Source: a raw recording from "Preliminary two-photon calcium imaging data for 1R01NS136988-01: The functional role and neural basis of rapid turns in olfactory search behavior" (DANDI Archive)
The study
In the fly's central complex, GLNO neurons relay self-motion information through the paired noduli to the compass (EPG) neurons, which track heading. The authors image left and right GLNO neurons in tethered flying flies during mechanical or visual stimulation simulating rotation at different speeds, to ask how mechanosensation helps estimate self-rotation during rapid flight turns (saccades).

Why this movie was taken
It is one of many recordings, from a visual yaw motion session in one 3-day-old female Drosophila (sub-22; R76E11-Gal4 driving UAS-GCaMP7f and UAS-tdTomato). Left panel: GCaMP7f, brighter with calcium. Right panel: tdTomato, an activity-independent reference, same field; channels were assigned from their dynamics because the file's labels appear swapped. The two noduli lie one above the other; which is the fly's left is not stated, and the picture may be rotated or mirrored. This is an excerpt of a longer recording: 157 frames, 0 to 59.69 s, about 0.38 s apart, each averaging 6 raw frames, so faster changes are blurred. Background is subtracted, the image smoothed and enlarged 4x, and contrast fixed separately per panel. Motion and bleaching are uncorrected. Stimulus times, wing movements and scale are not given.

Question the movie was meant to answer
Does GLNO calcium signal in each nodulus change during a session with visual yaw motion, and if so how, compared with the tdTomato reference?

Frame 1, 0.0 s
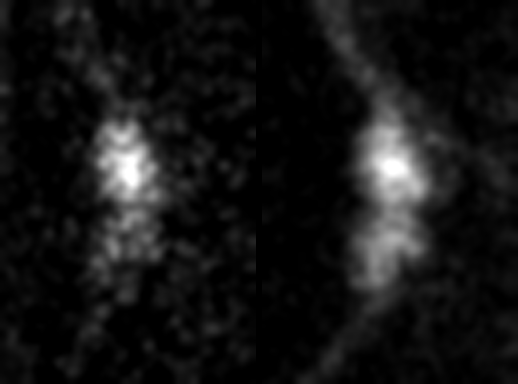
GLNO neurons gather self-rotation signals in the lateral accessory lobe and gall and send axons into the paired noduli of the central complex. Other work shows that they contact PEN neurons there, which shift the EPG heading bump around the compass as the fly turns. A left-right difference in GLNO activity could therefore tell the compass which way, and perhaps how fast, the fly is rotating. This session probes whether visual yaw motion drives that difference. GCaMP7f reports calcium entering the active terminals, while tdTomato reports how much labelled neurite is in focus.

In this frame tdTomato outlines both noduli as two abutting terminal fields, each joined by a neurite tract leaving on its far side. The upper nodulus carries more GCaMP7f signal than the lower, whose terminals are dim and grainy, and the tracts are barely above background. tdTomato is also stronger in the upper nodulus, so expression or focal depth explains part of the imbalance. The GCaMP7f contrast between the two looks steeper, which suggests that the upper terminals probably also hold more calcium. One frame cannot say whether this is a resting asymmetry or a response, because stimulus timing is unknown.

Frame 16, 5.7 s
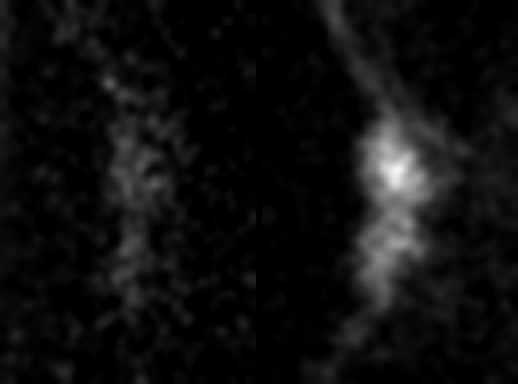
The GLNO neurons traded the lead between the two noduli within the first two seconds, then held it on the upper side, and have now fallen nearly silent on both. The lower terminals were as bright as the upper at 0.4 s and clearly led at 1.1 s, when upper GCaMP7f dipped; by 1.5 s the upper was ahead again. Upper signal flared near 1.9 s, when the incoming tract also brightened, so calcium rose in the axons as well as the terminals. It stayed well raised until 4.6 s while the lower faded, then roughly halved by 5.0 s and was low by 5.7 s. The plateau far outlasts GCaMP7f's own decay, with a half-time of about 0.28 s in fly visual neurons (PMC10060165), so input was sustained; the final drop is probably firing stopping or being inhibited.

Opposed changes such as the 1.1 s exchange would suit a rotation-direction signal, though the timing of visual motion and turns is unknown. In the final second the lower side stayed quiet while the upper lost its drive.

tdTomato stays bright in both noduli, with a much smaller loss in the upper, so focus cannot explain the collapse. The opening imbalance was therefore mostly activity, less expression or depth than I suggested.

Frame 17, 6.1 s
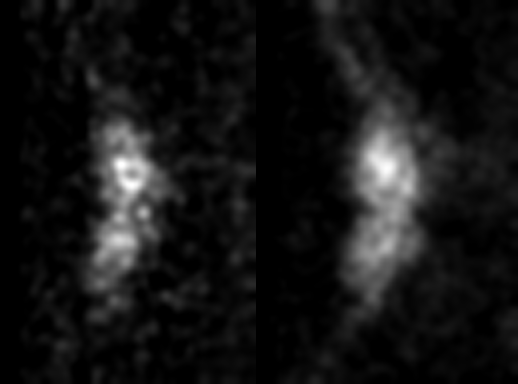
GLNO terminals in both noduli have become active together, within a single 0.38 s step. GCaMP7f rises from near background across both terminal fields, most strongly in a central patch of the upper nodulus. The lower nodulus is now clearly active too, while the upper incoming tract stays dim. GCaMP7f can rise this fast, so a brief burst of firing reaching both sides is plausible.

tdTomato shows that the brain moved: the noduli shifted sideways and changed outline, and the tracts faded as the plane changed. Neither nodulus brightened comparably in tdTomato, so movement may redistribute the signal but cannot explain the whole rise.

The noduli are therefore not locked in opposition, which weakens my direction-signal reading of the first episode. A shared input, perhaps linked to a change in flight or to body movement that also displaced the brain, probably acts here, with the remaining upper bias perhaps carrying direction. Without stimulus and wing records, visual and motor causes cannot be separated.

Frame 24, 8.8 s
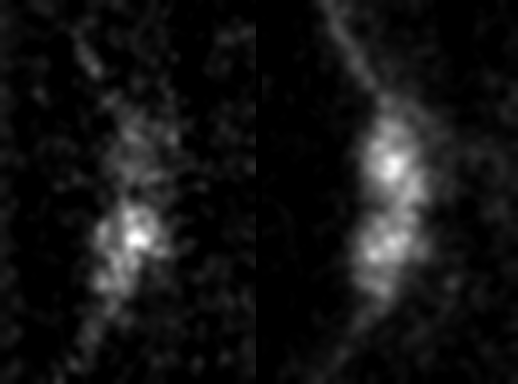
GLNO activity has switched sides: the neurons supplying the lower nodulus are now the active ones, and the upper terminals have gone nearly quiet. The joint activation stayed roughly balanced until 6.5 s, then the upper nodulus dominated from 6.9 to 7.7 s while the lower dimmed. Upper GCaMP7f was already falling at 8.0 s, before the lower terminals brightened sharply by 8.4 s; they have held that level to 8.8 s, with signal along their tract.

tdTomato stays bright in both noduli and remains slightly stronger in the upper, so neither movement nor expression explains the reversal.

This sequence revives the direction-signal reading I had weakened: joint activity was brief, and opposition is the more sustained pattern here. A reversal of perceived or intended rotation, from visual motion or the fly's own turning, is a plausible cause. Upper activity falling first fits lost drive followed by recruitment of the other side, but crossed inhibition is also possible, and frame averaging limits the timing.

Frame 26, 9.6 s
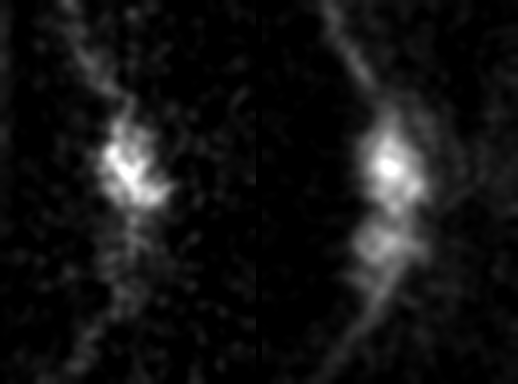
GLNO activity has switched back: the neurons supplying the upper nodulus are now strongly active and the lower terminals have quieted, so the lower side's bout lasted only about a second. At 9.2 s upper GCaMP7f had already risen sharply while the lower terminals kept a reduced signal; by 9.6 s the upper was brighter still and the lower faint. The upper tract brightened without a matching tdTomato gain, so calcium probably rose along the incoming axons too.

The lower GCaMP7f signal more than halves from 8.8 to 9.6 s. Lower tdTomato drops by about 14% in step with it and the noduli hardly move, so a little GCaMP7f light reaching the tdTomato channel is as likely a cause as focus; either way the loss of calcium is real, as is the upper rise.

This return strengthens the direction-signal reading. Here the two sides overlap, unlike the previous switch, although lingering calcium and frame averaging could create that overlap. Crossed inhibition or opposite changes in shared rotation input would both fit. Such a short bout could reflect a brief turn by the fly or alternating visual motion.

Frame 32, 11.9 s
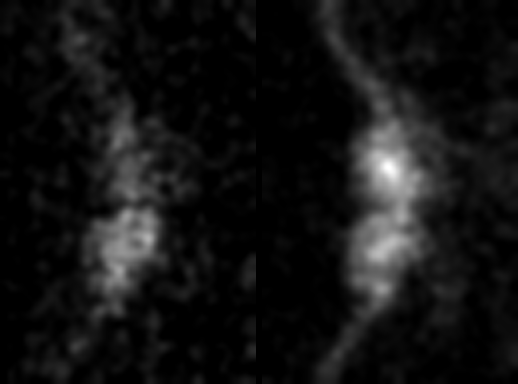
GLNO activity has switched sides again: the neurons supplying the lower nodulus are active and the upper terminals have fallen to a residue. The upper bout lasted about 2 s, staying strong until 10.7 s with calcium still high in its incoming tract, so the axons were probably driven throughout. Upper GCaMP7f then fell stepwise, slightly at 11.1 s, further at 11.5 s and by about a third in the last step. The lower terminals began a weak rise by 11.5 s and brightened clearly by 11.9 s.

tdTomato stays bright in the upper nodulus, so its fall is real. Lower tdTomato gains about 15% in the last step, far less than the roughly 80% jump in GCaMP7f, so the lower terminals truly gained calcium.

The upper drive again weakens before the lower side takes over, as at 8.0 s. Declining drive to one side with rising drive to the other would produce this, as would release from crossed inhibition. The bouts are unequal, which hints at self-generated turns, but an irregular visual sequence would look the same.

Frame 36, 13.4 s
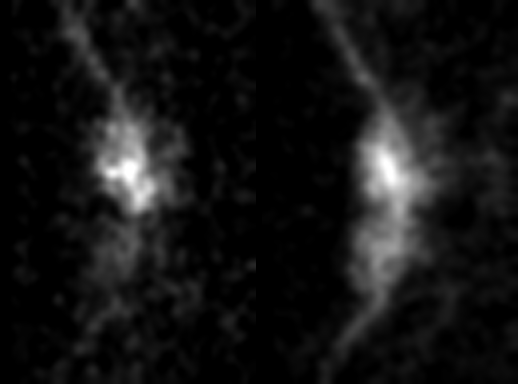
GLNO activity has switched sides again: the neurons supplying the upper nodulus are strongly active, while the lower terminals keep only a faint residue. The lower bout was short. Its GCaMP7f held through 12.2 s and eased to a moderate level by 12.6 s, a decline that could be calcium clearing after firing had dropped. The upper terminals stayed dim until 12.6 s, then brightened sharply at 13.0 s and further by 13.4 s, when calcium signal also filled their incoming tract.

tdTomato shows the upper nodulus lengthening and the boundary between the noduli blurring by 13.4 s, so the brain moved slightly. Upper tdTomato is about 13% lower at 12.6 s than at 13.4 s, whereas GCaMP7f more than doubles between them, so the rise is real.

The lower side weakened one step before the upper rose. Release of the upper side from crossed inhibition would give that order, and so would fresh drive to the upper neurons as the other side's drive lapsed. A new turn or a change in visual motion could supply it, and this movie cannot separate them.

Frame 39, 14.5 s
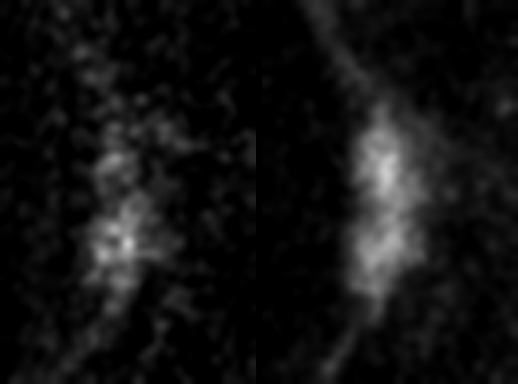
GLNO activity has switched sides again: the neurons supplying the lower nodulus are now the more active ones, and the upper terminals keep only a weak signal. Upper GCaMP7f held strong through 13.8 s, then dropped at 14.2 s while the lower terminals were still low; by 14.5 s the lower side was clearly brighter, with signal along its tract, and the upper had fallen further. The upper bout thus lasted little more than a second.

tdTomato stays bright in the upper nodulus at 14.2 s, so the first drop is real. It dims by 14.5 s as the noduli shift sideways, so a focal change may exaggerate the rest. Lower tdTomato changes little, which supports a true calcium rise there.

The upper side again fell one step before the lower rose, so lost drive on one side followed by gain on the other, or release from crossed inhibition, fits better than a simultaneous exchange. The last three lower-side bouts began roughly 3 s apart, which weakens my hint that irregular bouts point to self-generated turns. Alternating visual motion is equally plausible, though three onsets cannot establish a rhythm.

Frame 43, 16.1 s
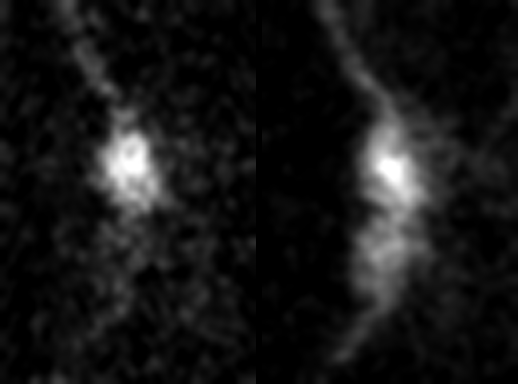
GLNO activity has switched sides again: the neurons supplying the upper nodulus are strongly active, and the lower terminals have faded to a faint residue. Lower GCaMP7f was at its bout's peak at 14.9 s, then dropped at 15.3 s in the same step that the upper terminals rose past it. The upper side strengthened through 16.1 s. Calcium signal becomes clear in the upper tract only at 16.1 s, after the terminals, probably because thin axons need stronger or longer firing to rise above background.

tdTomato rises in the upper nodulus and falls in the lower by about 14% each from 14.9 to 16.1 s. Opposite changes that follow each side's own GCaMP7f suggest some of that light enters the tdTomato channel more than they suggest a focal shift. GCaMP7f itself changes more than twofold on both sides, so the switch is real.

The simultaneous fall and rise fit opposite effects of one rotation input, or crossed inhibition faster than this sampling resolves. Upper bouts began near 9.2, 13.0 and 15.3 s, less evenly than the lower ones, so a fixed alternating rhythm looks less likely, though irregular visual motion remains possible alongside self-generated turns.

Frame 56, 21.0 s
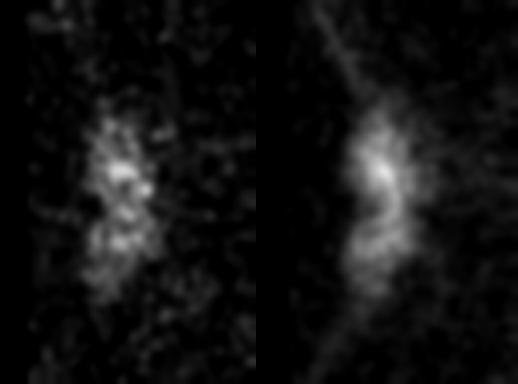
The GLNO neurons feeding the upper nodulus wound down, paused with the lower side weakly active, and then terminals on both sides became active together. Upper GCaMP7f fell quickly from 17.2 to 18.0 s, then declined unevenly, with a small recovery near 19.9 s, and was low by 20.3 s; tdTomato there fell only about 17% while GCaMP7f nearly halved. The slow later part outlasts GCaMP7f clearance, so firing probably tapered as the rotation input weakened or adapted.

The lower terminals rose modestly to near balance at 18.7 s, then faded again. Losing upper activity therefore recruited the lower side only weakly, which fits simple release from crossed inhibition poorly and favours separate drive to each side.

By 21.0 s GCaMP7f had risen in both noduli, most steeply in the lower. The brain also shifted, as at 6.1 s: the noduli moved sideways, their boundary blurred and upper tdTomato dimmed. Lower tdTomato changed little, so movement cannot explain that rise. A shared input linked to body movement or flight state remains possible, but the pairing is loose: a similar shift at 14.5 s came with the lower side active almost alone, and both sides were active at 0.4 to 0.8 s with little movement.

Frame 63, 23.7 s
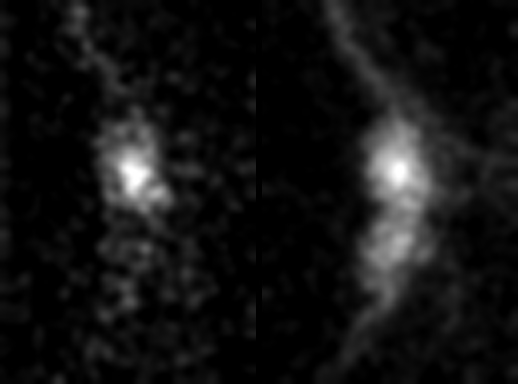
The GLNO neurons have gone from joint activity to an upper-sided bias, with the lower side dropping out before the upper side strengthens. GCaMP7f stays raised in both noduli through 21.8 s, even though tdTomato shows their outlines sharper again by 21.4 s, so the shared activity is not just a product of the brain shift. The lower terminals then dim from 22.2 s and are nearly silent by 23.3 s, while their tdTomato persists, so their loss of calcium is real.

The upper terminals also weaken by 23.0 s, then brighten through 23.7 s. Upper tdTomato is about as bright at 23.0 s as at 23.7 s, so this late rise is probably renewed drive rather than focus. The same order, joint activity and then upper dominance, followed the 6.1 s episode. A shared input at the start of a movement, giving way to a directional one, would fit, but two cases may be coincidence. The lower side's decline over about a second could be firing tapering off or calcium clearing after it stopped.

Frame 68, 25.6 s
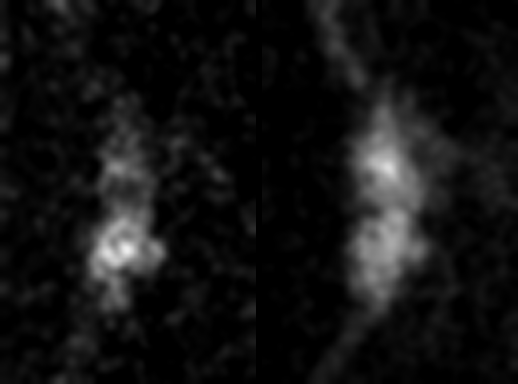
GLNO activity has passed from the upper nodulus to the lower, but through about a second in which both sides were active. Upper GCaMP7f eased from 24.1 s while the lower terminals rose, faintly at 24.5 s and more clearly by 24.9 s, when the two were roughly balanced. A small part of the upper nodulus then flared at 25.3 s without a matching tdTomato gain, so its drive probably returned briefly while the lower side stayed active. By 25.6 s the lower terminals dominated.

In that last step upper tdTomato dims and its tract shifts, so focus probably exaggerates the upper fall. Lower tdTomato changes far less than its GCaMP7f, supporting real recruitment there.

Strong mutual silencing fits this overlap poorly; separately graded drive to each side fits better, though averaging could merge rapid alternation. Joint activity here came without a large brain shift and gave way to lower dominance, so the sequence I proposed, of joint activity at movement onset followed by upper dominance, is not a consistent rule.

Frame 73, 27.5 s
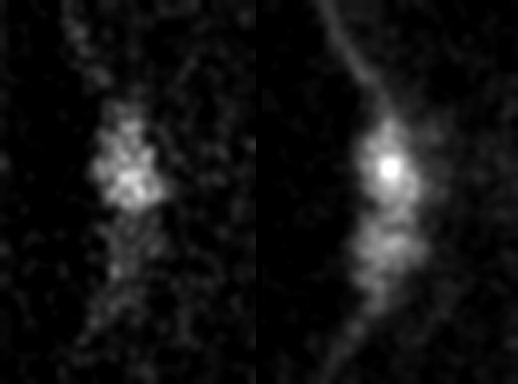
GLNO activity has returned to the upper nodulus, after the lower side's bout strengthened once more and then faded. The lower terminals eased at 26.0 s, with some upper signal present, then recovered at 26.4 s, when their tract also carried signal and the upper terminals were almost silent. Both sides were active at 26.8 s as the upper rose; by 27.2 s the upper dominated, and by 27.5 s the lower kept only a faint residue.

Between 26.0 and 27.2 s tdTomato changes by under a tenth on either side, yet GCaMP7f rises by half in the upper nodulus and falls by a third in the lower, so the reversal is real. The noduli jumped sideways at 26.4 s, one of the largest shifts so far, so focus may exaggerate that extreme; by 27.5 s they had settled.

That shift came with one side almost alone, which separates brain movement from joint activity. The sides oppose most sharply when one is strongly active and overlap during handovers. That suits graded, opposite rotation drive; crossed inhibition that grows with activity would also fit, so my previous argument excludes only constant mutual silencing.

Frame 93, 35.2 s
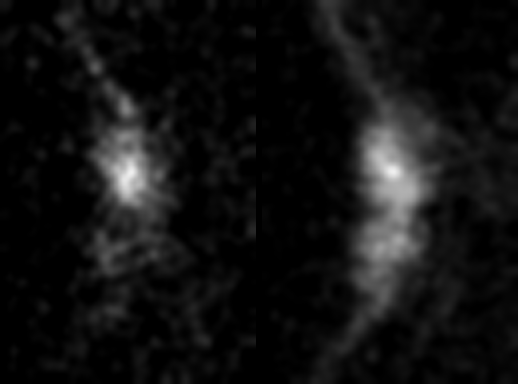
The GLNO neurons moved from upper dominance through a lull into several seconds of activity on both sides with the lead changing rapidly, and by 35.2 s the upper nodulus dominates again. Upper GCaMP7f stayed strong to 29.8 s but weakened by 30.2 s and further by 30.6 s with the lower still faint, so, as before, losing upper drive did not promptly recruit the lower side. By 31.4 s both were active; the lower led to 31.8 s, the upper at 32.1 to 32.5 s, the lower at 32.9 s, the upper modestly again by 33.7 s and the lower at 34.1 s, before the upper terminals and tract recovered and the lower faded.

tdTomato changes far less than GCaMP7f through these exchanges, and the noduli move little after 31 s, so the switches are real. The largest shift here, at 28.3 s, came with the upper side active almost alone.

From 31.4 to 33.3 s each side stayed well above its quiet level even while the other led, weakening my suggestion that opposition sharpens with activity. A shared drive with a rapidly varying directional bias fits better, perhaps from quick turns or small changes in visual motion. Leads lasted about a second or less, so averaging probably blends some exchanges.

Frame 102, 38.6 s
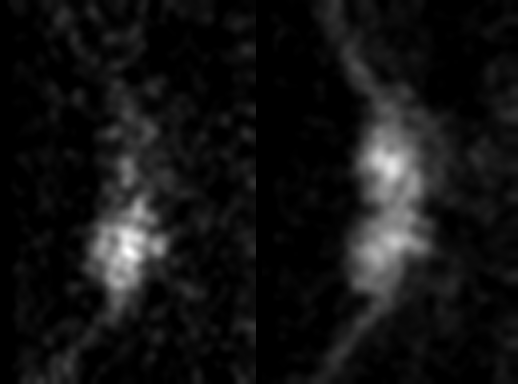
The GLNO neurons let their upper bias lapse, restored it, and then switched to the lower nodulus. Upper GCaMP7f fell by 36.0 s, and by 36.3 s both sides carried weak, nearly equal signal. The upper terminals recovered by 36.7 s and stayed active through 37.9 s, with calcium also in their tract, while the lower stayed faint. By 38.3 s the lower had taken over within a single step, and by 38.6 s it was brighter still, with signal along its own tract.

Upper tdTomato stays bright at 36.3 s, so the lapse is real. It dims by about an eighth at 38.3 s as the noduli shift slightly, which may exaggerate the upper fall, but lower tdTomato changes far less than its GCaMP7f.

A balanced state can therefore return to the same side instead of leading to a handover. Rotation input shrinking toward zero and recovering would do this, if both sides have tonic drive that rotation pushes oppositely. Because both sides were quieter in earlier lulls, that tonic level probably varies, perhaps with flight state.

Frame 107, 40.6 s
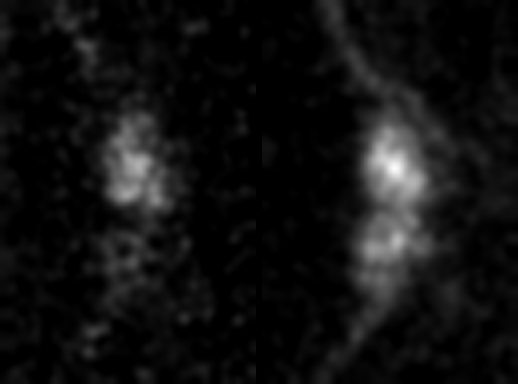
The GLNO neurons supplying the lower nodulus wound down gradually, and the upper side took over only after a brief lull. Lower GCaMP7f eased from 39.0 s and was weak by 39.8 s, when the upper terminals carried only a faint haze. By 40.2 s the lower was fainter still and the upper barely led; the upper then brightened abruptly by 40.6 s, with patchy signal in its tract.

Lower tdTomato stays fairly steady through 39.8 s, so that decline is real. Upper tdTomato gains about a tenth at 40.6 s with hardly any brain movement, while upper GCaMP7f rises by more than half, so the final rise is real as well.

The slow fall followed by a fast rise resembles the handover near 13 s. Lower firing probably tapered, or stopped while calcium cleared, before new upper drive arrived. Both sides were weak at the crossover, unlike the stronger overlap near 31 s, which again suggests that shared drive varies separately from directional bias. A pause between opposite rotations would fit, whether visual or self-generated.

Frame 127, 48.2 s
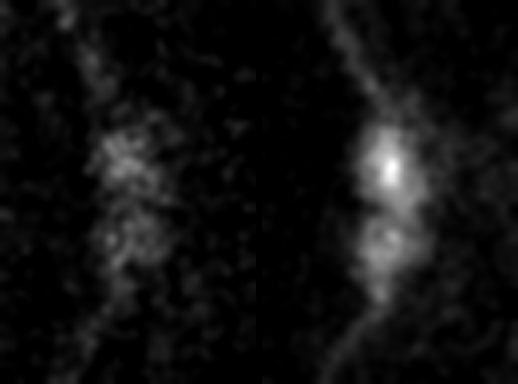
The GLNO neurons handed activity to the lower nodulus and back, passed through a second upper bout, and then sank into a weak, nearly balanced state. The upper terminals stayed strong to 42.1 s; the lower led from 42.9 to 44.0 s with the upper still partly active, and by 44.4 s the upper dominated while the lower and its tract kept moderate signal. The two were nearly even at 45.2 s, the upper led strongly again at 46.3 s with the lower faint, the sides were about equal by 47.1 s, and by 48.2 s both had dimmed, the upper barely ahead.

tdTomato shows the noduli shifted and their boundary blurring from 42.9 to 44.0 s, so some of that overlap is less certain. At 48.2 s, however, tdTomato is bright in the upper nodulus and fairly steady in the lower, so the quieting is real. The strong signal at 46.3 s makes bleaching an unlikely cause.

Bias probably shrank first, as the lower side rose to meet the upper after 46.3 s, and shared drive fell afterward. Rotation input fading toward zero, then a lower flight or arousal drive, would fit.

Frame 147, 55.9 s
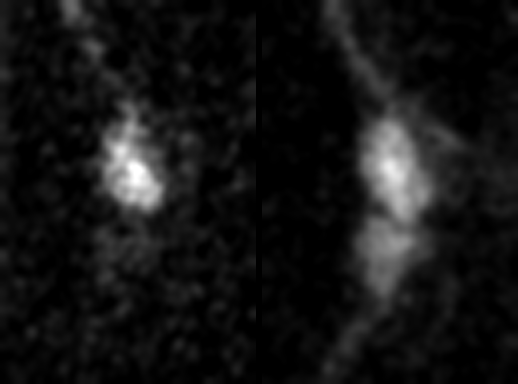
The GLNO neurons left their weak, balanced state through a lower-sided bout, then switched abruptly to a sustained bias toward the upper nodulus. Both sides were nearly quiet at 49.7 s, and the upper flickered up briefly at 50.1 s. The lower terminals were clearly active from 50.9 to 51.7 s, with a dip between, while the upper was nearly quiet. At 52.0 s both were active with the upper ahead, and by 52.4 s the upper dominated. It then stayed strong to 55.9 s, with signal in its tract, as the lower faded to a residue.

tdTomato persists in both noduli, and the upper gains about a fifth where GCaMP7f more than doubles, so the reversal is real.

Upper GCaMP7f made most of its rise within about 0.75 s and then fluctuated around a high level, drifting up only slightly. That is abrupt recruitment followed by sustained firing, as if a rotation drive switched on and persisted, more than a slow ramp.

The weak state was only a lull. The quick recovery suggests a passing drop in shared drive, perhaps between turns or visual motion epochs, more than a lasting fall in arousal.

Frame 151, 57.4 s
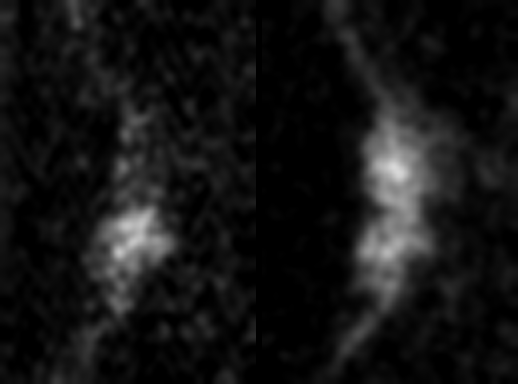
The GLNO neurons have handed activity from the upper nodulus back to the lower, ending the long upper bias with a graded fall and then an abrupt takeover. Upper GCaMP7f eased from 56.2 s and kept falling through 57.0 s, while the lower terminals rose slightly at 56.2 s and stayed weak. The two were nearly balanced at 57.0 s; within the next step the lower brightened sharply, with calcium signal in its tract, and the upper fell to a residue.

tdTomato shows the boundary between the noduli blurring from 56.2 s, so brain movement may mix some signal between them. However, the upper nodulus stays bright and the lower changes little from 57.0 to 57.4 s, so the reversal is real.

This slow-fall, fast-rise shape, seen near 13 and 40 s, now recurs. GCaMP7f clears more slowly than it rises, so part of that asymmetry probably belongs to the indicator. Underneath, rotation drive probably shrank through zero and reversed, whether from visual motion or the fly's own turning.

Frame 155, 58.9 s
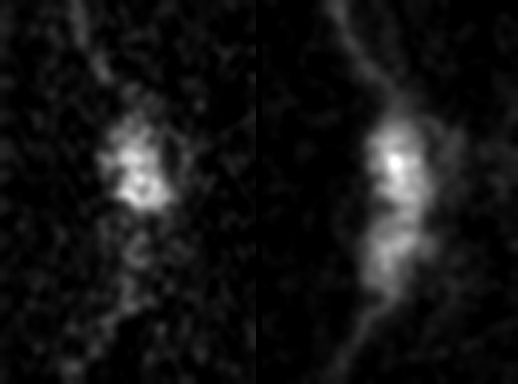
The GLNO neurons have returned activity to the upper nodulus after a lower-sided bout of only about a second. Lower GCaMP7f stayed strong through 58.2 s, with signal in its tract, while the upper terminals were nearly quiet. By 58.5 s the lower had dropped and the upper had risen to a similar, moderate level. By 58.9 s the upper dominated, with calcium also in its tract, and the lower kept a faint residue.

Upper tdTomato gains only about a tenth at 58.9 s while GCaMP7f rises by about three quarters, and lower tdTomato changes little, so both the rise and the fall are real.

Both sides swap here within about 0.75 s. A fall this fast is close to the indicator's own limit, a half-decay of about 0.28 s in other fly neurons (PMC10060165), so my last note probably gave it too much credit for the slower falls, which more likely reflect firing that tapered. A fast reversal of rotation drive, from a brief turn or a change in visual motion, would produce this balanced midpoint, though averaging could blend an abrupt switch.

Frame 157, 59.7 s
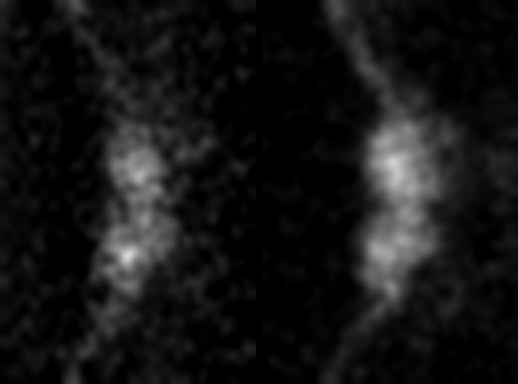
The GLNO neurons are handing activity back to the lower nodulus as the excerpt ends, after upper dominance of less than a second. The upper terminals still led at 59.3 s, when the lower carried only a slight haze. By 59.7 s the lower had risen sharply, with calcium in its tract, while the upper had dropped to a moderate level.

Upper tdTomato loses about a tenth in that last step, and lower tdTomato gains a little, each in step with its own GCaMP7f and without brain movement. GCaMP7f changes several times more, so the exchange is real. The remaining upper signal could be calcium still clearing or continued firing, and averaging could blend the two states.

Across the minute, GLNO calcium changed in both noduli far more than tdTomato did, mostly in opposition but with shared activity and shared lulls. A signed rotation signal riding on a variable common drive explains this best. Whether visual yaw, the fly's own turning or both supply it remains open without stimulus and wing records.

